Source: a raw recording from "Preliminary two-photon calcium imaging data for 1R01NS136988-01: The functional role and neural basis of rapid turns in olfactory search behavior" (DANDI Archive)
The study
The authors image GLNO neurons, which relay self-motion information through the paired noduli to the heading-tracking EPG compass neurons of the fly central complex. Tethered flying Drosophila receive mechanical or visual stimulation simulating rotation at different speeds, to ask how mechanosensation contributes to estimating self-rotation during rapid flight turns (saccades).

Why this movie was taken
It is one of many sessions from several flies, here with visual yaw motion; it was not chosen for what it shows and may be uneventful. Female, 3 days old (sub-28), UAS-GCaMP7f;UAS-tdTomato x Gal4-R76E11. The two noduli lie one above the other; which is the fly's left is not stated. Left panel: GCaMP7f, brighter with calcium. Right panel: tdTomato, activity-independent reference, same field. Channels were identified from their dynamics because the file's labels appear swapped. It is an excerpt (raw frames 1608-2549 of 3104, about 15.7 Hz), 6 averaged per frame, about 0.38 s apart, 0 to 59.67 s; background subtracted, smoothed, fixed contrast per panel, no motion or bleaching correction. Stimulus times, wing movements and scale are not given.

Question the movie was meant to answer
Does GLNO calcium in each nodulus change during a visual yaw session, and how do the two sides compare over time, relative to the reference channel?

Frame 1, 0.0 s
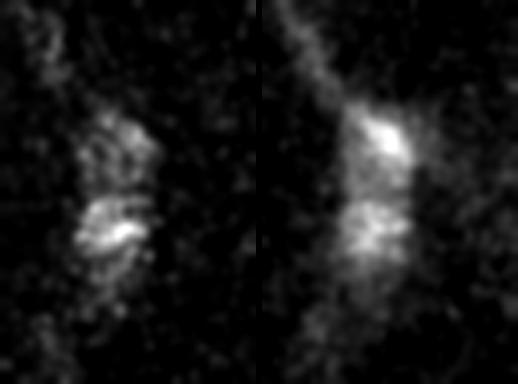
GLNO neurons gather signals in the gall and lateral accessory lobe on each side of the brain and send axons to the paired noduli. There, other work shows, they contact PEN neurons, which also receive heading signals from EPG cells in the protocerebral bridge. PEN activity that differs between left and right, because each side is modulated by turn direction, is thought to push the EPG heading bump around the compass. A yaw stimulus could therefore drive the two GLNO populations in opposite directions, and comparing GCaMP7f between noduli tests this.

At the start the two sides are unequal: GLNO terminals in the lower nodulus carry more calcium signal, strongest in a band across the neuropil, while those in the upper nodulus are dimmer and patchy. More labelled membrane in the lower nodulus is an unlikely explanation, because tdTomato is at least as strong in the upper one, with a bright focus near where a labelled neurite bundle joins it. That bundle is only faint in GCaMP7f.

The lower-side terminals are thus probably more active now, by ongoing turning, visual drive or resting bias. One frame cannot separate these from uneven GCaMP7f expression or depth of focus, and without stimulus times or left-right identity no turn direction can be assigned.

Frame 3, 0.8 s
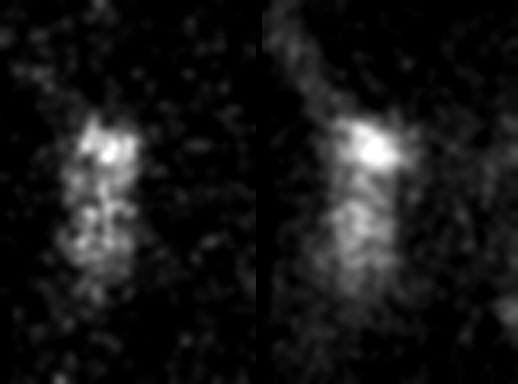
The calcium balance between the two GLNO populations tips toward the upper nodulus within 0.8 s. The band of high calcium in the lower terminals breaks up by 0.4 s and dims further, while the upper terminals brighten mainly in the last step, most strongly near where the neurite bundle enters. This reversal weakens a fixed resting bias or uneven GCaMP7f expression as the main cause of the initial asymmetry.

Opposite changes would fit a shift in turn-related drive, with calcium being cleared from one side's terminals as spiking brings it into the other's. GCaMP7f is fast enough to follow this.

The brain also moves, and both channels shift together, but movement explains the two sides unequally. With the shift followed, GCaMP7f in the upper terminals rises by about 70% while tdTomato there gains only a few per cent, so that rise is mostly calcium. In the lower nodulus GCaMP7f falls by about a quarter and tdTomato by about a sixth, so much of that early loss could be movement. One noisy swing cannot establish a yaw response.

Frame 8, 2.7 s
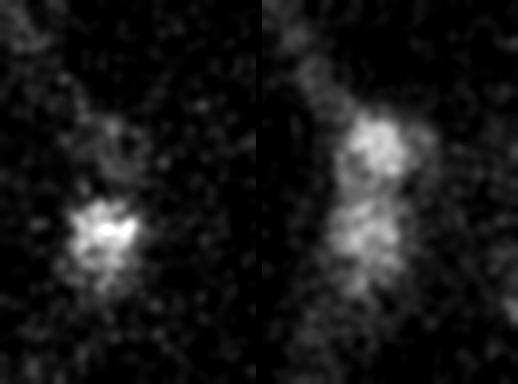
The calcium balance between the two GLNO populations reverses, this time well beyond what movement explains. The upper terminals reach their highest GCaMP7f signal around 1.1 s, stay raised at 1.5 s and still hold about two-thirds of it at 1.9 s, when the lower ones have barely stirred. By 2.3 s the upper terminals have dropped and the lower ones lead, and by 2.7 s calcium fills the lower terminals while the upper ones are barely above background. tdTomato stays bright in both noduli, dimming somewhat at the upper focus and rising slightly in the lower, too little to account for the swing. This strengthens the calcium reading of the earlier reversal.

The likely cause is a reversal of turn-related input that lets firing fall on one side, so pumps clear its calcium, while it recruits the other. Fall and rise share the same steps, so this is a direct trade without a shared quiet period, and either oppositely tuned inputs or inhibition between sides could produce it. Such a reversal could change which PEN population is modulated more, but whether visual yaw or the fly's own turning caused it remains unknown.

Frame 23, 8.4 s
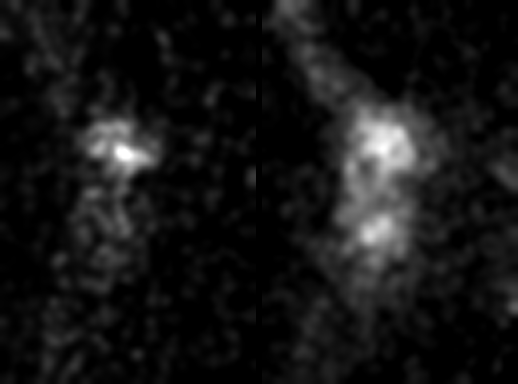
The GLNO populations are active in bouts of quite different length, and the upper side interrupts the lower side once before taking over. The lower terminals' calcium stays high from 2.7 s to about 4.6 s and then drops by 5.4 s, when both sides are low. A weak, brief bout in the upper terminals follows at 5.7 and 6.1 s, reaching about half their earlier strength and roughly twice the lower signal. By 6.5 s the lower terminals have regained the lead, and they fall again by 7.7 s. At 8.4 s the upper terminals light up more strongly, especially in a small patch. tdTomato persists in both noduli and is no brighter in the upper one at 8.4 s than at 6.1 s, so the patch is mostly calcium.

The lower side's two seconds of high calcium outlast what GCaMP7f would retain from one early burst, so firing probably continued and then stopped within a second. The lows near 5.4 and 8.0 s argue against strict push-pull, yet the exchange at about 6.2 s is direct, so both kinds of handover occur. PEN cells probably receive a one-sided signal whose sign can flip for only about half a second. Yaw stimulus and self-generated turns remain indistinguishable.

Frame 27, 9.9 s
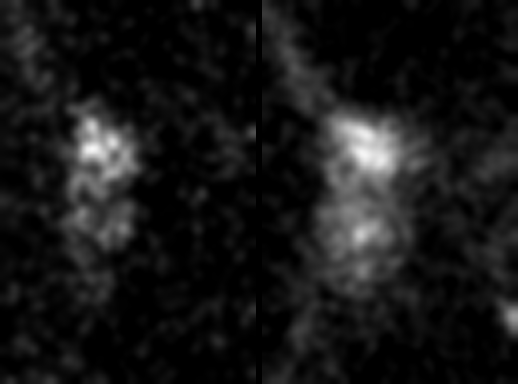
The upper-side GLNO population goes through a fuller bout of activity, then partly subsides while the lower side barely stirs. Calcium spreads from the small patch to fill the upper terminals by 8.8 s and stops sharply at the lower nodulus, as expected if each population's arbors largely occupy one nodulus. It stays high at 9.2 s, strongest near the tdTomato focus, then eases to about 70% of its peak at 9.9 s. tdTomato remains bright there throughout, so the rise and partial fall are mostly calcium, although tissue shift partly reshapes the pattern.

The sustained signal suggests firing that continues for more than a second, with the slow easing combining a falling spike rate, calcium clearance and indicator decay. The lower terminals' small gain at 9.6 and 9.9 s leaves the upper side clearly in the lead. A weak overlapping input to the lower side would slightly shrink the left-right difference available to PEN cells, but not cancel it.

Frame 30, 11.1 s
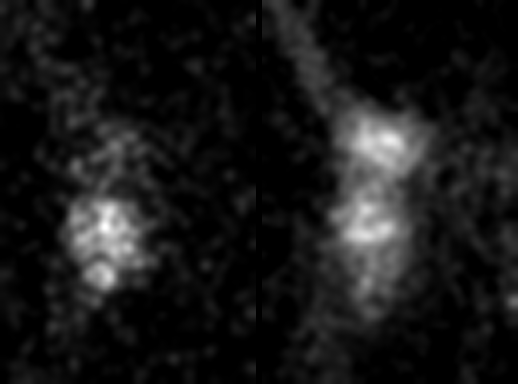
The GLNO populations now trade dominance directly, the lower side becoming active before the upper has gone quiet. The upper terminals are still strong at 10.3 s, with the lower ones weak. By 10.7 s the lower terminals rise to match or slightly exceed the upper ones, and by 11.1 s calcium fills them, including a distinct round patch at the far edge, while the upper terminals drop close to background.

tdTomato stays clear in both noduli. Its focus is bright at 10.3 s, so the GCaMP7f hotspot there may be partly movement, and its later dimming there and modest gain in the lower nodulus exaggerate the swing without explaining it.

Overlap at 10.7 s followed by rapid upper-side loss suggests new excitation arrived as the old drive was withdrawn, probably through oppositely tuned inputs or inhibition between sides. PEN cells could thus receive a reversed imbalance within about 0.8 s.

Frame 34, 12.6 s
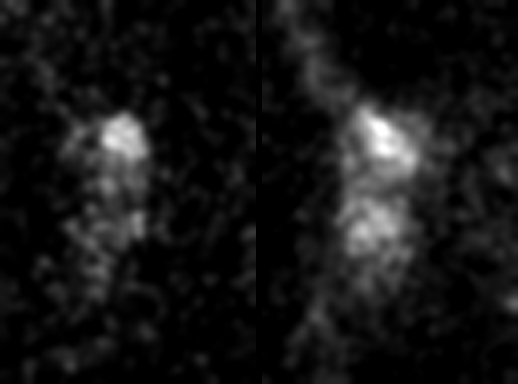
The upper-side GLNO population begins a new, localized rise after the lower side winds down. Calcium in the lower terminals falls between 11.1 and 11.5 s, then ebbs to a patchy remnant by 12.6 s. The round patch at their far edge is gone by 11.5 s, so it was a brief hotspot or passing tissue shift, not a lasting compartment. The upper terminals are only weakly active at 11.9 and 12.2 s, then a compact patch jumps well above its surroundings at 12.6 s.

tdTomato also brightens and elongates at the upper focus, so movement probably sharpens the patch. But that focus was already bright at 12.2 s, when GCaMP7f there was dim, so a calcium rise remains likely.

The fast onset and slower loss fit abrupt excitation followed by tapering firing, calcium clearance and indicator decay. Unlike the direct trade at 10.7 s, this handover passes through weak activity on both sides, so reciprocal inhibition need not explain every switch. The patch resembles the 8.4 s onset and may mark terminals recruited first.

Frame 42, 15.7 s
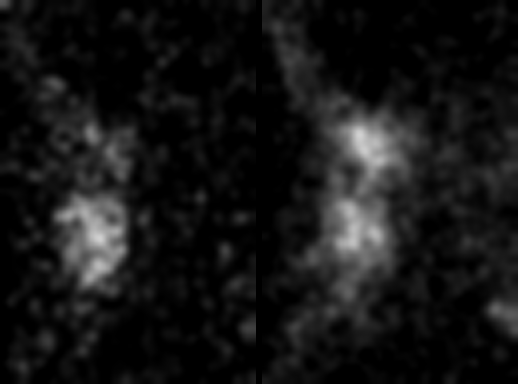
The upper-side GLNO population sustains a bout about as long as the one that began at 8.4 s, then yields to the lower side. Calcium spreads from the 12.6 s patch through the upper terminals, peaks near 13.8 s and stays high through 14.5 s, while the lower terminals remain weak. By 15.3 s the upper signal has collapsed and the lower terminals are rising; they dominate at 15.7 s. The tdTomato focus is still bright at 15.3 s, so the collapse is calcium, although its dimming at 15.7 s slightly exaggerates the final contrast.

A plateau of about 2 s outlasts what GCaMP7f decay would leave after one brief burst, so firing probably continued under maintained turn-related drive, giving PEN cells a prolonged one-sided signal. The drop from 14.5 to 15.3 s suggests that drive ended abruptly, as the lower side was recruited. The persistent hotspot lies near the densest tdTomato label, so the first-lit patch may simply hold more labelled membrane rather than terminals recruited first.

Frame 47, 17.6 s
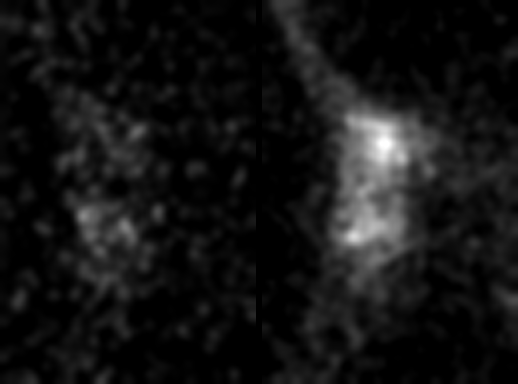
The lower-side GLNO population now holds its own sustained bout, then goes quiet without the upper side taking over. Calcium fills the lower terminals from 15.7 through 16.8 s, dims by 17.2 s and is only a weak remnant at 17.6 s, while the upper terminals stay low throughout. tdTomato remains bright in both noduli, even as GCaMP7f collapses, so tissue movement cannot account for the loss.

A plateau of more than a second again implies continued firing, so both populations can sustain activity as well as produce brief bouts. PEN cells probably received a one-sided signal opposite to that of the preceding upper bout. The later fall, over about 0.8 s, fits withdrawal of excitation followed by calcium clearance and indicator decay. Because the upper terminals do not rise, inhibition from a newly active opposite side is not needed to end this bout. The end of a yaw movement or of the fly's own turning effort could each remove the drive.

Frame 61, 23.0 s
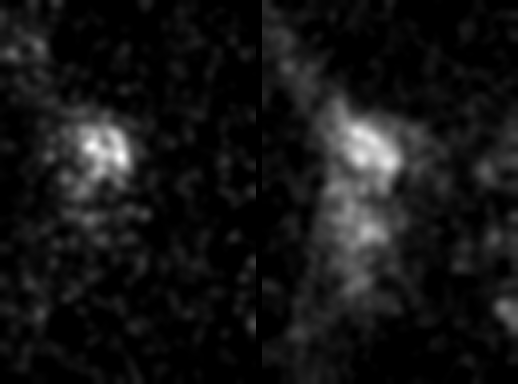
The upper-side GLNO population takes over in two steps, and keeps the lead longer than in any earlier bout. Calcium rises in its terminals at 18.4 s, spreads across the nodulus at about half of full strength by 18.7 s, and sags by 19.5 s without losing the lead. It becomes much stronger by 20.3 s, stays high at 21.0 and 22.2 s and is only moderately lower at 23.0 s, while the lower terminals remain near background. tdTomato persists in both noduli, and its upper focus was already bright when GCaMP7f was low at 17.6 s, so the bout is mostly calcium.

The first step lasts nearly 2 s, too long for one brief burst, so drive was probably maintained at a lower level and then strengthened to keep the terminals firing for a further 2.7 s. PEN cells could therefore receive a one-sided signal of constant sign for about 5 s, as a sustained yaw stimulus or steady turning effort might produce. The quiet at 17.6 s was thus a short gap before an upper-side handover, although the lower side still declined first, so inhibition from the upper side remains unnecessary.

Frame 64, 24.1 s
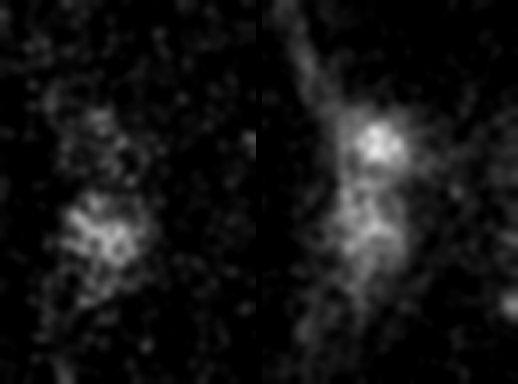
The GLNO populations trade dominance directly, ending the long upper-side bout as the lower side is recruited. By 23.3 s the upper terminals have lost most of their calcium signal, while the lower ones have risen from near background to a similar, modest level. The lower terminals dominate by 23.7 s and hold that lead at 24.1 s, with only faint calcium left in the upper ones. The tdTomato focus in the upper nodulus stays bright throughout, and the lower nodulus gains only modestly, so movement may enlarge the lower rise but cannot produce the reversal.

Loss and gain within the same 0.4 s resemble the trade near 10.7 s, and suggest a shared cause: a reversal of turn-related drive reaching both sides, or inhibition of one by the other. Averaging hides which changed first. Even after nearly 3 s of maintained activity, the imbalance reaching PEN cells could therefore flip in under a second, with little sign of a lingering upper-side signal. Whether the visual yaw or the fly's steering reversed remains unknown.

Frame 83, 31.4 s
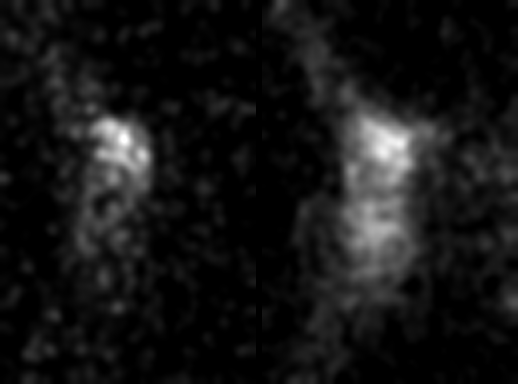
The lower-side GLNO population stays favoured for nearly 7 s from 23.4 s, waxing and waning before the upper side takes over. Calcium in the lower terminals peaks near 25 s, sags to about half by 26.4 s, recovers by 26.8 s, dips again and is strong from 28 to 29.5 s. The upper terminals remain near background throughout, so the lead never reverses. tdTomato in the lower nodulus holds up far better than GCaMP7f during the sags, so these are mainly calcium.

Repeated same-side excitation, such as successive turns in one direction or a varying drive, fits better than one steady plateau. PEN cells would then receive a bias of constant sign but changing strength.

By 30.2 s both populations are weakly active, then calcium fills a crescent of upper terminals by 31.4 s; tissue shift probably shapes the crescent. This handover again passes through a low, shared state. It also falls about 12.5 s after the one near 17.9 s, which itself followed the brief upper takeover near 5.4 s by the same interval. The upper-to-lower trades at 10.7 and 23.4 s are spaced alike. Such regularity hints that a repeating input, possibly the yaw stimulus, sets the switches.

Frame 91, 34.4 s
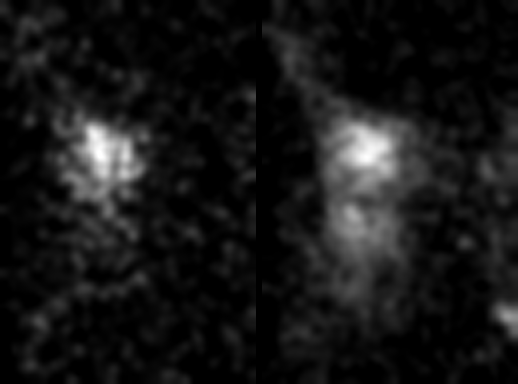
The upper-side GLNO population stays in command for at least 3 s, a bout comparable to the long one before 23.3 s, while the lower terminals stay weak. Calcium is patchy at 31.4 and 31.7 s, then strengthens into a compact region by 32.5 and 32.9 s. It dips at 33.3 s, falls to about half its peak at 33.7 s and is strong again at 34.0 and 34.4 s.

The tdTomato focus persists throughout, and although it peaks with GCaMP7f at 32.9 s, it loses less than a fifth during the dip. The dip is therefore mostly a real fall in calcium, as a brief pause or weakening of firing would produce. The lower side does not rise to fill it. Replacement of the 31.4 s crescent by a fuller patch suggests it was a partial view or early filling, not a distinct set of terminals.

Continued or repeated excitation is needed, because one early burst would have faded rather than recovered. PEN cells probably receive a bias of constant sign, and the lower side's quiet fits sustained lack of drive or inhibition.

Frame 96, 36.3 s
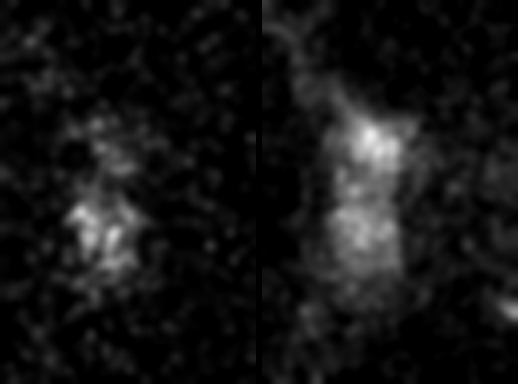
The GLNO populations flip dominance almost within one 0.38 s step, ending an upper-side lead of nearly 6 s, only slightly longer than the one that ended at 23.4 s. Calcium stays high in the upper terminals through 35.6 s and dims somewhat by 36.0 s, while the lower ones remain near background. By 36.3 s the upper signal is only a weak remnant, while the lower terminals jump from faint to dominant. The upper tdTomato focus remains bright, so the loss is mostly calcium; tdTomato firms up in the lower nodulus, which may exaggerate the gain there.

Such a fast fall is near what GCaMP7f decay allows, so upper-side firing probably stopped abruptly. The slight dimming at 36.0 s hints that upper drive weakened before the lower side was recruited, favouring a reversing shared input over inhibition by the lower side, though one noisy frame cannot settle it.

This is the third upper-to-lower switch in a series spaced about 12.7 s apart, after those at 10.7 and 23.4 s. Self-generated turns are less likely to keep such regular time unless the fly is steering with a repeating stimulus, so the series favours externally timed visual drive.

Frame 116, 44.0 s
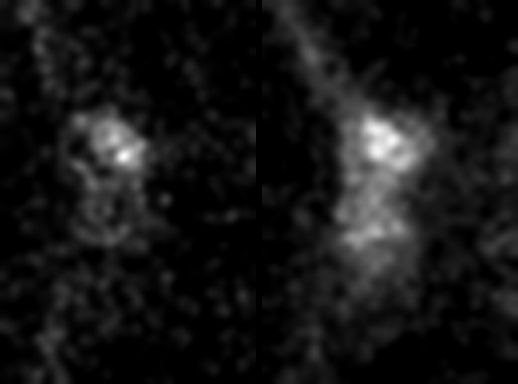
The GLNO populations swap dominance three times in under 8 s, a faster exchange than the long upper-side bout before it. Calcium fills the lower terminals more evenly by 37.5 s, peaks near 38.2 s and falls by 39.0 s, when both sides are weak and the lower one leads slightly. The upper terminals fire a short bout from 39.4 to 40.5 s, the lower ones take over near 40.8 s and lead until 42.5 s, and the upper ones dominate again from 43.2 s after another shared low. The upper tdTomato focus is already bright at both lows, so each upper rise is mainly calcium.

Most lower-to-upper handovers so far have crossed at about a quarter of bout strength, whereas upper-to-lower ones, including that at 40.8 s, cross nearer 40%. The first swing at 0.5 s is an exception. Simple symmetric mutual inhibition would not predict that difference; unequal drive or response of the two sides might.

The timing again repeats. The takeover near 42.9 s follows that at 30.3 s by 12.6 s, and the short upper bout near 40 s lies about two such cycles after the one near 14 s. PEN cells would therefore alternate between opposite biases in a largely repeating sequence, with bouts whose strength varies from cycle to cycle.

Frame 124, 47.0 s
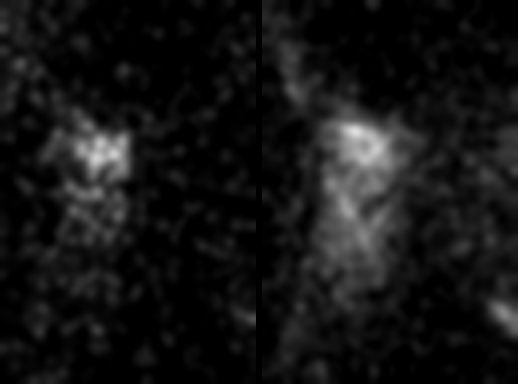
The upper-side GLNO population expands its 44.0 s rise into another sustained bout of nearly 3 s. Calcium fills most of the upper terminals by 44.4 s and stays high through 46.7 s, ending sharply at the border with the lower nodulus, whose terminals remain weak. The small hotspots change position between frames, so they are probably noise and tissue shift rather than fixed sites of strong input.

Maintained firing is again the best explanation, and PEN cells probably receive a steady one-sided bias after the rapid alternation just before. The same circuit therefore supports brief and long bouts within seconds, as expected if duration follows the turn-related drive rather than a fixed burst length.

At 47.0 s the upper signal weakens by about a quarter, with the lower terminals still close to their quiet level. The tdTomato focus also dims and reshapes, so movement contributes. Upper drive may be starting to fall, but the upper side still leads clearly.

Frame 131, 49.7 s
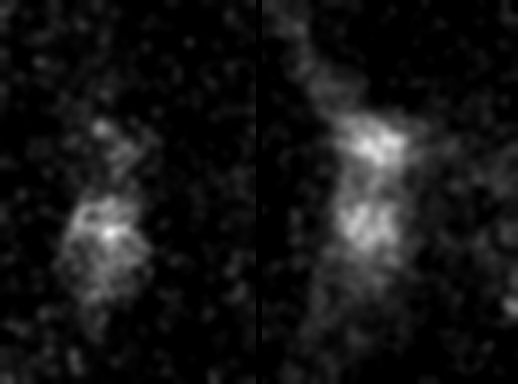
The GLNO populations hand over from upper to lower in a hesitant, two-stage way. The lower terminals gain briefly at 47.4 s and subside, while the upper terminals ebb to about half strength by 47.8 s, still well above the lower ones, and partly recover at 48.2 s. Both sides are weak and level at 48.6 s. By 49.0 s a core of the lower terminals leads, and calcium fills most of the lower nodulus by 49.7 s.

The upper tdTomato focus stays visible, so the upper loss is mostly calcium. tdTomato also strengthens in the lower nodulus from 49.0 s, so movement may inflate that gain, though not the reversal.

Upper-side drive probably faltered and briefly resumed before stopping, while lower-side excitation built over several hundred milliseconds. Losing about half a bout's strength without a lower-side takeover suggests each side's drive varies partly independently. The shared low at 48.6 s shows that upper-to-lower switches need not be direct. Even so, this switch comes about 12.4 s after the one at 36.2 s, so its date fits the regular series although its shape differs. PEN cells probably received a weakened bias before its sign reversed.

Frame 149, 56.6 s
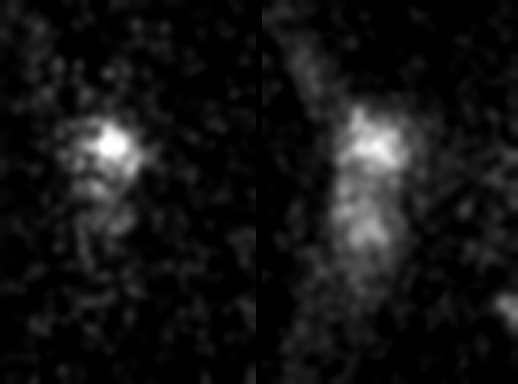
The lower-side GLNO population fires in two bouts separated by a lull, and only after a second lull does the upper side take over strongly. Calcium fills the lower terminals through 50.9 s and falls to its quiet level by 52.0 s. The upper terminals then show a weak rise at 52.0 and 52.4 s, about a fifth of a full bout, and lead briefly. The lower terminals return from 53.2 to 54.3 s, then fall again by 55.5 s. The tdTomato focus in the upper nodulus stays bright at both lows, so the terminals are quiet rather than out of view.

The upper side takes over near 55.6 s, and by 56.6 s its terminals light up in an intense patch, although tdTomato there is little brighter than at 52.0 s, so this is mainly calcium.

The first lull is followed by only a faint upper response, so lower-side silence alone does not release a full upper bout. A drive that reverses weakly and briefly would explain it, and the lull falls one cycle of about 12.6 s after the short upper bout near 40 s. The 55.6 s takeover likewise follows that at 42.9 s by 12.7 s. PEN cells would thus receive a repeating sequence in which small reversals sometimes register and sometimes hardly do.

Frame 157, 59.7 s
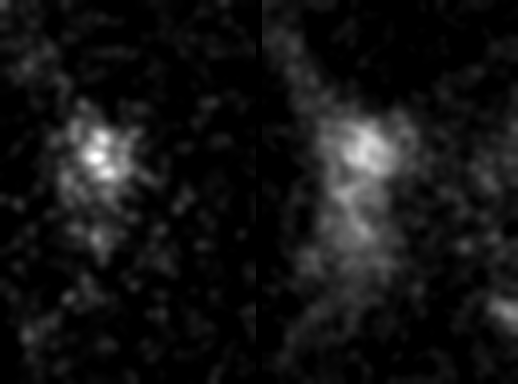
The upper-side GLNO population fires in two bouts separated by a lull, the counterpart of the lower side's interrupted activity just before. Calcium fills the upper terminals through 57.8 s, drops at 58.1 s and reaches its lowest level at 58.9 s, then returns at 59.3 s and persists at 59.7 s. Even at the trough the upper terminals keep about twice the signal of the lower ones, which stay at their quiet level throughout. The upper tdTomato focus stays bright through the lull, so firing probably paused or weakened.

Here a pause on one side brings no response on the other. This favours separate turn-related excitation over mutual inhibition alone.

Over the minute, each nodulus changes well beyond its reference signal, and strong activity is mostly one-sided. The pattern repeats about every 12.6 s, with lower-to-upper takeovers near 5.4, 17.9, 30.3, 42.9 and 55.6 s. Other flies given visual yaw in the same dataset show a similar cycle, whereas a mechanosensory session does not. The timing therefore probably comes from the visual programme. Whether GLNO cells follow the image motion directly or the steering it evokes cannot be resolved without stimulus and wing records.

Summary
GLNO neurons carry self-motion signals to the paired noduli. Other work shows that PEN cells, which receive GLNO input there [PMC9477501], alternate between noduli with turn direction in walking flies and shift the EPG heading signal [PMC5440168]. Here, GLNO terminals in each nodulus fire in bouts, and strong activity is mostly confined to one side at a time. The lower side leads at 0.0 s, and dominance has reversed twice by 2.7 s. Bouts range from under a second, such as a weak upper one at 5.7 to 6.1 s, to several seconds. The upper side leads for over 5 s from 17.9, 30.3 and 42.9 s, and the lower side, with fluctuations, from 23.4 to 30.3 s. Between these, the sides exchange more quickly. Same-side activity also sags or pauses, at 26.4 and 52.0 s (lower) and 33.7 and 58.9 s (upper). Much of the sequence repeats about every 12.6 s. Maintained calcium implies continued or repeated firing, and its loss implies reduced drive followed by clearance and indicator decay. An externally timed, reversing drive to the two sides, perhaps with some inhibition between them, fits best. GLNO-type inputs are thought to be inhibitory [PMC9477501], so an active nodulus may mean suppressed PEN cells there.

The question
The movie answers this in large part. GLNO calcium clearly changes in both noduli, rising about fourfold between quiet and active periods, mostly as opposed one-sided bouts (correlation between sides about -0.7). The lower side dominates at 11.1 s and the upper at 23.0, 44.0 and 59.7 s. tdTomato changes only by about a fifth. However, it rises and falls with GCaMP7f on the same side even after tissue shift is followed, and does so in the other flies too. Leak of GCaMP7f signal into the reference, or movement linked to turning, could cause this, so exact amplitudes are unreliable. Lower-to-upper takeovers near 5.4, 17.9, 30.3, 42.9 and 55.6 s, and upper-to-lower ones near 10.7, 23.4, 36.2 and 48.6 s, are each about 12.6 s apart. Three other flies shown visual yaw have a 12.6 to 12.9 s cycle. In the two recorded over nearly the same part of the session, it largely keeps step with this one, whereas one mechanosensory session lacks it. The bouts are therefore probably locked to the visual yaw programme. Without stimulus times, wing records or left-right identity, direction tuning is unknown, and direct visual drive cannot be told from steering that follows the stimulus.

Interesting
1. The repeating sequence contains small counter-events whose strength varies. Short upper bouts near 1.1, 13.8 and 40 s fall on the same phase as a mere lower-side sag at 26.4 s and a faint upper rise at 52.0 s. A fixed visual input may thus be scaled by the fly's steering or state. Confidence is moderate. Responses averaged over many cycles, alongside wing-beat records, would test it.

2. Handovers may be asymmetric. Lower-to-upper switches tend to cross at a lower shared level (12.3, 30.3, 55.6 s) than upper-to-lower ones (2.1, 10.7, 36.2, 40.8 s). Confidence is low, because the difference is not statistically firm and 0.5, 48.6 and 52.5 s are exceptions. Unequal drive could produce it. Mirrored yaw stimuli across flies would test it.

3. A pause on one side need not release the other: the lower side stays quiet through the upper lull at 58.9 s, and the upper side barely responds at 52.0 s. Mutual inhibition alone is therefore probably insufficient. Confidence is moderate, since the pauses may be stimulus-driven. Silencing one GLNO population while imaging the other would test their coupling.

4. The neurite bundle joining the upper nodulus is faint in GCaMP7f, yet its signal roughly doubles while the upper terminals are active. It also holds far less tdTomato, so little labelled membrane explains much of its faintness, and calcium probably rises in the neurites too. Confidence is moderate. Single-neuron labelling and motion-corrected ratios would separate neurite from terminal signals.

